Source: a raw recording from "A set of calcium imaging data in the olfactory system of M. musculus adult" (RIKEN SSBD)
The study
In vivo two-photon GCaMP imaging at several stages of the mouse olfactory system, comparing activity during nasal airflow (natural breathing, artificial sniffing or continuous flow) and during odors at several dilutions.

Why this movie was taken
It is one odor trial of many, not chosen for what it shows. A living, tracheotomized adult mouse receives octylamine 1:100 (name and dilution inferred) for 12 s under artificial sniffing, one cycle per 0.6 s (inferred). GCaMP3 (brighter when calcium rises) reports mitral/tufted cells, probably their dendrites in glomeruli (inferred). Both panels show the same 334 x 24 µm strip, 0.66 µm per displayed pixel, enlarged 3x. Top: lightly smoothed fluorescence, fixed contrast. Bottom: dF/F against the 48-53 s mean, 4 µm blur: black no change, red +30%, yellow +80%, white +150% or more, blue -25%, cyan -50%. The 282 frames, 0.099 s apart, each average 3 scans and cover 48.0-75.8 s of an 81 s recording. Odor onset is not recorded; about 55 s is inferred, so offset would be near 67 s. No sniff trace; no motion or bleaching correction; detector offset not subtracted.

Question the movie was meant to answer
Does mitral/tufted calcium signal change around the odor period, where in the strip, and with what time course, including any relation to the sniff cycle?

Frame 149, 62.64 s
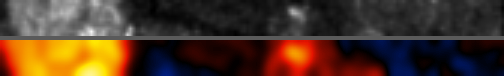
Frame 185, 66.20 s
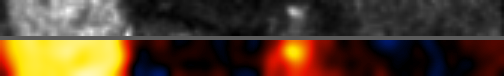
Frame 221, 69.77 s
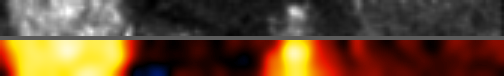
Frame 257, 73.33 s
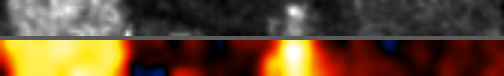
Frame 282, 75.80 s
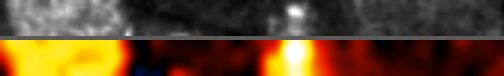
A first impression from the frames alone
Sniff pacing collapses near the expected odor offset while calcium stays high. Mitral/tufted calcium in the first territory swings about 15% either side of its average at 67 s, but only about 4-6% by 69 s, while the average stays near +110%. The mid-strip site loses its rhythm over the same seconds as its average climbs (measured in the notes). Neighbouring frames at 62.25 and 62.64 s differ plainly, whereas 69.37-72.54 s look nearly uniform. The indicator followed single sniffs just before, so slow decay alone does not explain a steady signal, and saturation is unlikely because the first territory had reached higher values at 55.8 s. Inference: the drive changes from phasic to tonic, through mucus-retained amine, after-discharge in the tufts, or a change to steadier odor flow. The note that repeat trials do the same argues for a stimulus-linked transition. Which cause applies is open.

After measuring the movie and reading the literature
Smell response outlasts odor but barely follows sniffs
In four of four recordings of one mouse brain area, two spots stayed bright for about eight seconds after a smell probably ended, while their strong brightening with each sniff shrank to roughly the small level seen in clean air.

Three tests that the causal claim needs could not be run: an odor record, a flow record, and imaging of receptor input in the same glomeruli. No other odor or blank was available. A fourth, brightness matching for B, was tried and is impossible, because B is brighter after odor than ever before.

What is seen, in 4 of 4 octylamine trials of one field: during odor, A and B swing about 10-16% either side of their mean with each artificial sniff, and within 2-4 s of the presumed offset they swing 1-3%. In the main movie A stays near 2.7-2.9 times baseline while B climbs to 4.1 times. The first reader's observation is right.

Two qualifications matter. The fall is gradual, and A keeps a significant residue until about 72 s in 4 of 4. In absolute units A's swing drops from 0.28-0.35 to 0.06-0.09 of baseline, against 0.02-0.05 before odor, and B ends slightly above its pre-odor swing in 4 of 4. So the large odor-paced component disappears, and about the clean-air rhythm remains on a raised background. That is milder than a collapse of pacing.

Timing supports odor offset: C steps up 12.07-12.26 s after onset in every trial. C also stays rhythmic at the sniff frequency in 4 of 4, so the pump very probably did not stop. However, C's phase moves by about 35-75° after offset in 4 of 4, more than clock mismatch seems to explain, so a change in flow shape is not excluded.

Processing is unlikely to have produced the result in A. Averaging three scans and smoothing are identical before and after offset; small blocks show the same fall, so it is not cancellation; odor windows equally bright keep an 11.8-13.0% swing, though trial 30 has only two; motion is at most 0.10 µm. The excerpt ends at 75.8 s, so how long the signal lasts is unknown. For B, compression at high brightness may contribute.

Mechanism is untested. Retained odorant (about 40%) explains duration but not B's rise; network discharge with release from inhibition (about 35%) explains the rise and C's step; a mixture remains possible. The first reader was right to leave this open.

The nearest paper opened, PMC6597857, already reports incomplete odor clearance and M/T excitation outlasting input under artificial inhalation. PMC8059884 and PMC13066794 report tonic and long post-odor signals. What is left is the combination in one trial. I call it a reproducible new case of a known kind, with the source paper unread.

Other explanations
1. Sniffing stopped, became continuous or changed shape at offset. Against a stop: C stays rhythmic at 1.664-1.680 Hz in 4 of 4. For a change: C's phase after offset differs from the odor period by about 35-75° in 4 of 4 and keeps moving; clock mismatch explains only part (inference). Stop or continuous flow about 5%; some change of flow shape about 15%.
2. Odor carry-over in tubing or mask. Against: C's timed step in 4 of 4, and carried-over odor should still be paced. For: no odor record, and a level that fills every phase of the cycle would lose pacing. About 8%; hard to separate from retention.
3. Saturation. A: contradicted in 4 of 4 by brightness matching, though trial 30 has only 2 windows; under 5%. B: cannot be tested (0 matched windows), so its reduced swing could partly be compression; about 25% as a contributor.
4. Slow indicator decay: means hold or rise for about 8 s after single cycles were followed; about 1%.
5. Motion or focus: shifts of at most 0.10 µm; about 2%.
6. ROI averaging of out-of-phase parts: block analysis shows the same fall in A; about 1%. Not run for B.

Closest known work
Nearest opened: PMC6597857 (passages), artificial inhalation with two-photon GCaMP of M/T cells. It attributes small post-stimulus transients to incomplete odorant clearance from the nose and reports M/T excitation outlasting OSN input, often longer than the 4 s between sniffs. Same: prolonged and post-odor excitation. Differs: 0.25 Hz, and no fall in sniff modulation at offset in the passages read. Left as new: only the within-trial pattern here, a bright post-odor state with sniff modulation back near clean-air size, beside a neighbor that steps up at offset.

PMC8059884 (passages): glutamate on M/T dendrites; slow return after offset, and in awake mice tonic increases without respiratory modulation. Differs: tonic signals described while odor is present.
PMC13066794 (passages): long-lasting M/T glomerular OFF responses, tentatively from release of inhibition. Differs: ON and OFF patterns inverted, whereas A and B stay excited; awake mice; no sniff pacing found.
PMC6397952 (passages): bulb neurons encoding sniff-to-sniff concentration change; no persistent tonic signal found.
PMC3027679 (passages): synchronized and non-synchronized firing classes; no offset switch found.

Not opened, titles in reference lists only: Matsumoto 2009 (persistent mitral discharge) and Patterson 2013 (odor afterimage), the likeliest direct precedents.

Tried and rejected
Rejected as explanations: flow stopping, saturation for A, ROI cancellation in A and motion. Not rejected: saturation for B, and a change in flow shape. A re-emergence of B's rhythm at a new phase was considered as a separate finding and not claimed: only 2-3% of the mean and at C's phase, so surrounding neuropil can explain it. My earlier idea that airflow pacing is actively occluded after odor is weakened by the absolute amplitudes. Searches for receptor block, amine retention and an exact precedent gave no match by title or abstract; the allowance then ran out.

